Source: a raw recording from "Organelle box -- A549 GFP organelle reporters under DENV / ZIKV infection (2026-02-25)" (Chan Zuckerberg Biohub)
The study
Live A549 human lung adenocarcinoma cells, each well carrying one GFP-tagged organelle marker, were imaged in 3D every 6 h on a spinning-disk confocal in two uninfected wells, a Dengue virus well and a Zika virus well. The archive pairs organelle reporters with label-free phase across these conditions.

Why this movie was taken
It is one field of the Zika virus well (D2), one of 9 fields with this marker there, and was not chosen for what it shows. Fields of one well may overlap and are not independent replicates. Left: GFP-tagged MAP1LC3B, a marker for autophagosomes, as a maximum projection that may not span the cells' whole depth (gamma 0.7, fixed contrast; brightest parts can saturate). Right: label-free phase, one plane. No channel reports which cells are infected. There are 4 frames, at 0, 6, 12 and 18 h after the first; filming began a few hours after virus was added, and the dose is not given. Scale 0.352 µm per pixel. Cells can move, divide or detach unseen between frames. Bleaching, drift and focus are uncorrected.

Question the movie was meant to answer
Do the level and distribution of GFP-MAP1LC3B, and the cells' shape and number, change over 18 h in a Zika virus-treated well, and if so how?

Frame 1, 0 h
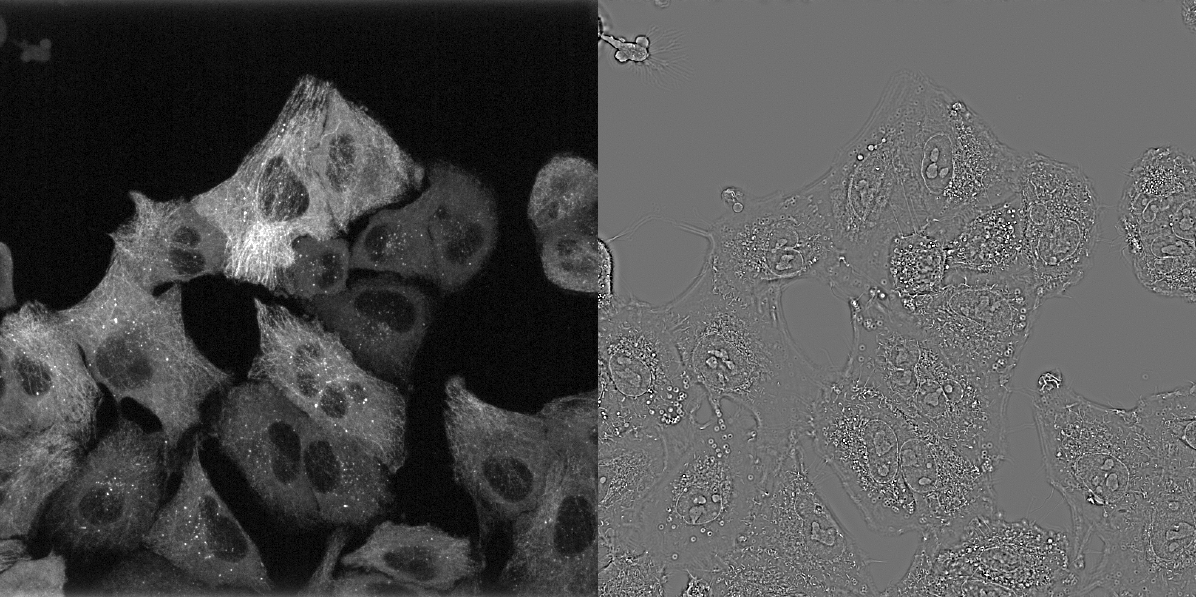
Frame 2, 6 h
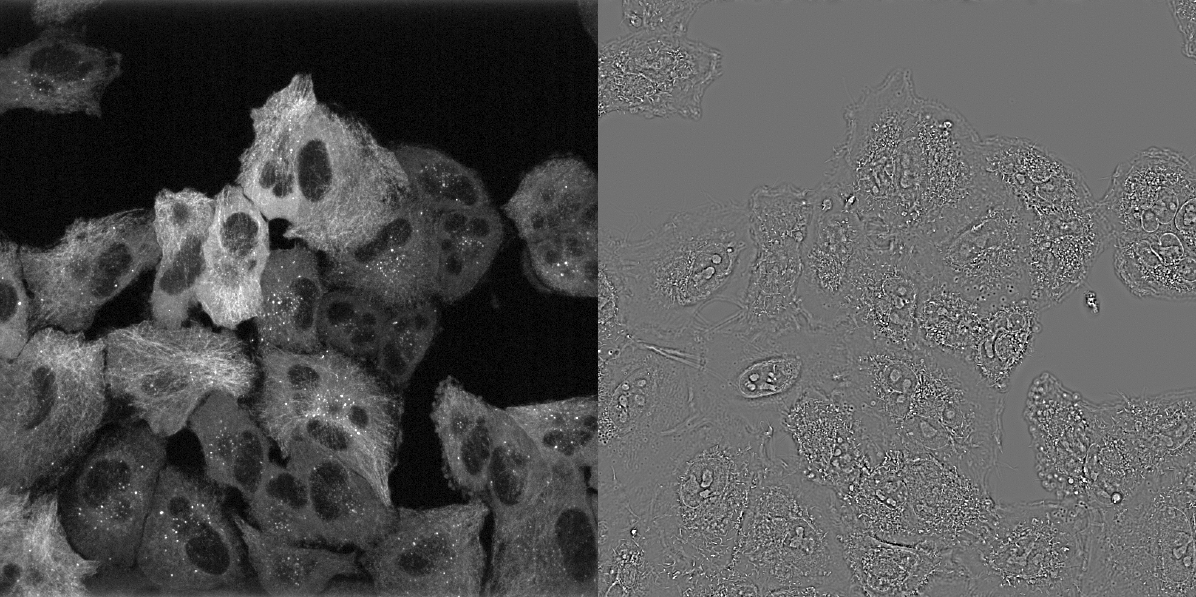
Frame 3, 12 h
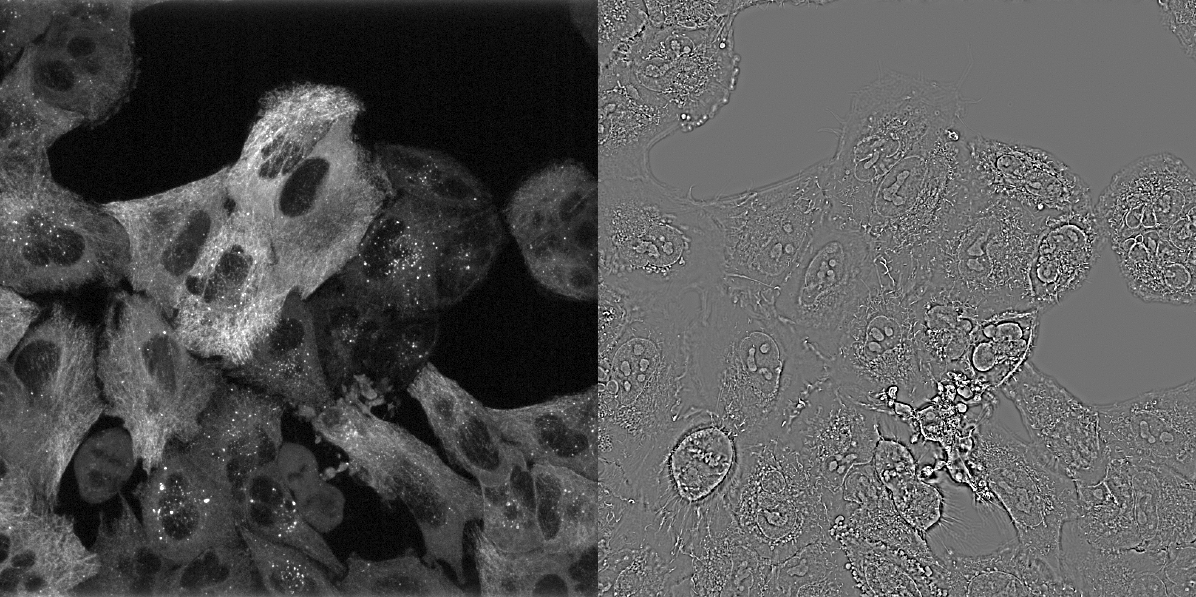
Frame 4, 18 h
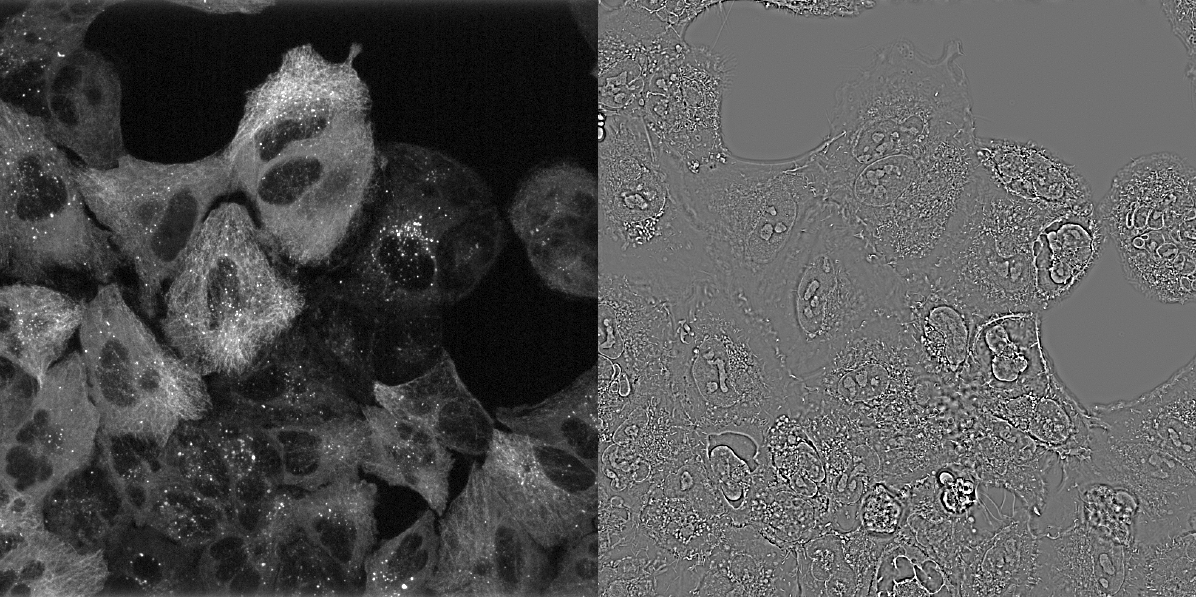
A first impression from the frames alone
Sharp smooth borders appear around nuclei with granular cytoplasm, without an obvious LC3B rim. Phase shows smooth, high-contrast outlines at 12 h at the free edge. They persist there and appear in further cells by 18 h. Some enclose a nucleus and granular cytoplasm with clear cytoplasm outside; others look like empty pockets. They were common in the Zika fields and at most rare in the uninfected ones. One inference is that organelles contract inside a cage-like boundary, as vimentin forms around Zika replication sites. Others are ER-derived vacuoles, macropinosomes, a cell engulfed by another, or a retracting cell lying over its neighbour. The missing LC3B rim argues weakly against LC3-associated phagocytosis or an autophagic compartment, although a dim rim could be missed in a projection. These may be more than one kind of structure.

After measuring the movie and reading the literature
Large clear spaces beside nuclei in Zika wells
Late in filming, some lung cells in all three Zika-well fields viewed, but in neither uninfected field, show large sharp-edged clear spaces beside a compact nucleus and organelles, most likely the vacuole swelling already known from Zika infection.

What could not be tested comes first: with one phase plane, a GFP projection, no membrane or viral marker and one Zika well, nothing here proves that the spaces are closed, inside one cell, ER-derived or caused by the virus.

What is seen is clear. In the Zika field no cell has a large pocket at 0 h and one free-edge cell has crescents beside its nucleus at 6 h. About four cells at 12 h and seven at 18 h have sharp borders with clear space around or beside a compact nucleus and granules. At two free-edge sites matched by position, an outer and an inner border appear by 12 h and the space between looks wider at 18 h. LC3 puncta lie in the islands, and no bright rim surrounds the spaces.

The same look is present in 3 of 3 Zika fields and 0 of 2 uninfected fields; the one Dengue field has honeycombs of small vacuoles in about three cells. These counts are unblinded, and an automatic finder showed no Zika excess, though it missed visible cases and marked gaps.

Two ZIKV_1 pockets have GFP of 9.8 and 18.7 against 63-76 beside them and 2.9 in bath. A gap between uninfected cells is at bath level, 2.5 against 2.1. So the best pockets are not open gaps, unless a neighbour covers them. Other boxes went the other way: the main edge lumen equals its island (11.4 against 12.0) and exceeds the rim (7.2), two ZIKV_1 boxes barely differ from cytoplasm, and some boxes are brighter than their surroundings. Some were misplaced, but that was judged afterwards. Projection can hide a dark lumen, and edge-enhancing reconstruction can sharpen borders; neither explains absence from the uninfected fields.

The best explanation, about 70%, is vacuoles of the known Zika cytopathic effect. The nearest opened source, PMC6971992, summarises ER-derived vacuoles and paraptosis-like death; later papers report vacuoles in neural progenitors and myoblasts. The original could not be opened. Macropinosomes would look alike. Cages reported in Zika-infected A549 cells could keep the island compact but do not predict pockets with septa.

No paper comes with the record. This is a new case of a known kind. What is left is the large-pocket form in live A549 cells and a possible contrast with Dengue, which one Dengue field cannot establish. The archive's ER-marker wells and phase stacks would be the direct test.

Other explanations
Overlap, retracting cells or gaps between cells (about 15%, more for individual outlines): an uninfected gap has GFP at bath level (2.5 against 2.1) with retraction fibres crossing it, unlike the measured Zika pockets. But a gap partly covered by a neighbour would also sit between bath and cytoplasm, so this is not excluded without a stack. Rounded mitotic or dying cells give sharp outlines in all wells.
Organelle mass condensed in a vimentin/microtubule cage without vacuoles (about 10%): fits the compact island and the reported cages in Zika-infected A549 cells; does not predict empty pockets with septa. Can coexist with vacuoles.
Macropinosome-derived vacuoles (about 20%, counted within the vacuole explanation): same appearance; needs fluid-phase dye.
Cell engulfed by another (under 5%): the enclosed nuclei at the two followed sites look like nuclei present at 6 h, but cells were matched by position only.
LC3-positive phagosome or autophagosome (under 5%): no bright rim; a dim rim not excluded.
Focus, reconstruction or projection artefact (under 5%): phase is one reconstructed plane, whose edge enhancement can sharpen borders and make lumens look empty; GFP is a projection, so it cannot show a closed lumen and can hide dark lumens. Neither explains matching dark GFP areas at several pockets or 0 of 2 uninfected fields under the same processing.

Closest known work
Nearest opened: PMC6971992 (passages read), review: time-lapse and EM of extensive ER-derived vacuoles and paraptosis-like death in Zika-infected cells. Same: virus, massive vacuoles. Differs: no A549 phase series with LC3 in the passages read.
Original, Monel et al. 2017 (PMC5470047): not in the open collection, known only through citing papers.
PMC9555206 (passages read): names HeLa, fibroblasts and astrocytes for Monel; vacuoles in infected neural progenitors by EM, more at 72 h.
PMC7508361 (passages read): vacuolization in infected myoblasts at 48 h, no autophagy-type alterations by EM.
PMC13288479 (passages read): Zika-infected A549 cells with vimentin cages around replication vesicles and a microtubule cage around these plus the nucleus by about 24 h; fixed stains, vacuoles not in the passages read.
PMC9431523 (passages read): Zika-infected A549 cells round and lose impedance from about 24 h; vacuoles not in the passages read.
PMC10754076 (text searched, no match). PMC12968617 (abstract only): vimentin cage in Dengue and Zika.
Left as new: the large-pocket, nucleus-island form in live A549 cells with no bright LC3 rim, and its contrast with the Dengue honeycomb.

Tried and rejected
Automatic pocket detection failed: at 18 h it gave 2, 5 and 3 hits in Zika fields, 5 in Dengue, 4 and 2 in uninfected fields. Taken at face value it shows no Zika excess; its outlines mark gaps and thin lamellae and miss obvious pockets and the honeycomb, so it is evidence neither way, and the difference between wells rests on unblinded viewing. GFP dimming in vacuolated cells was not claimed, since a bright cell dims too. GFP boxes gave mixed results. ZIKV_6, DENV_6 and two uninfected fields were not opened (limit of five).

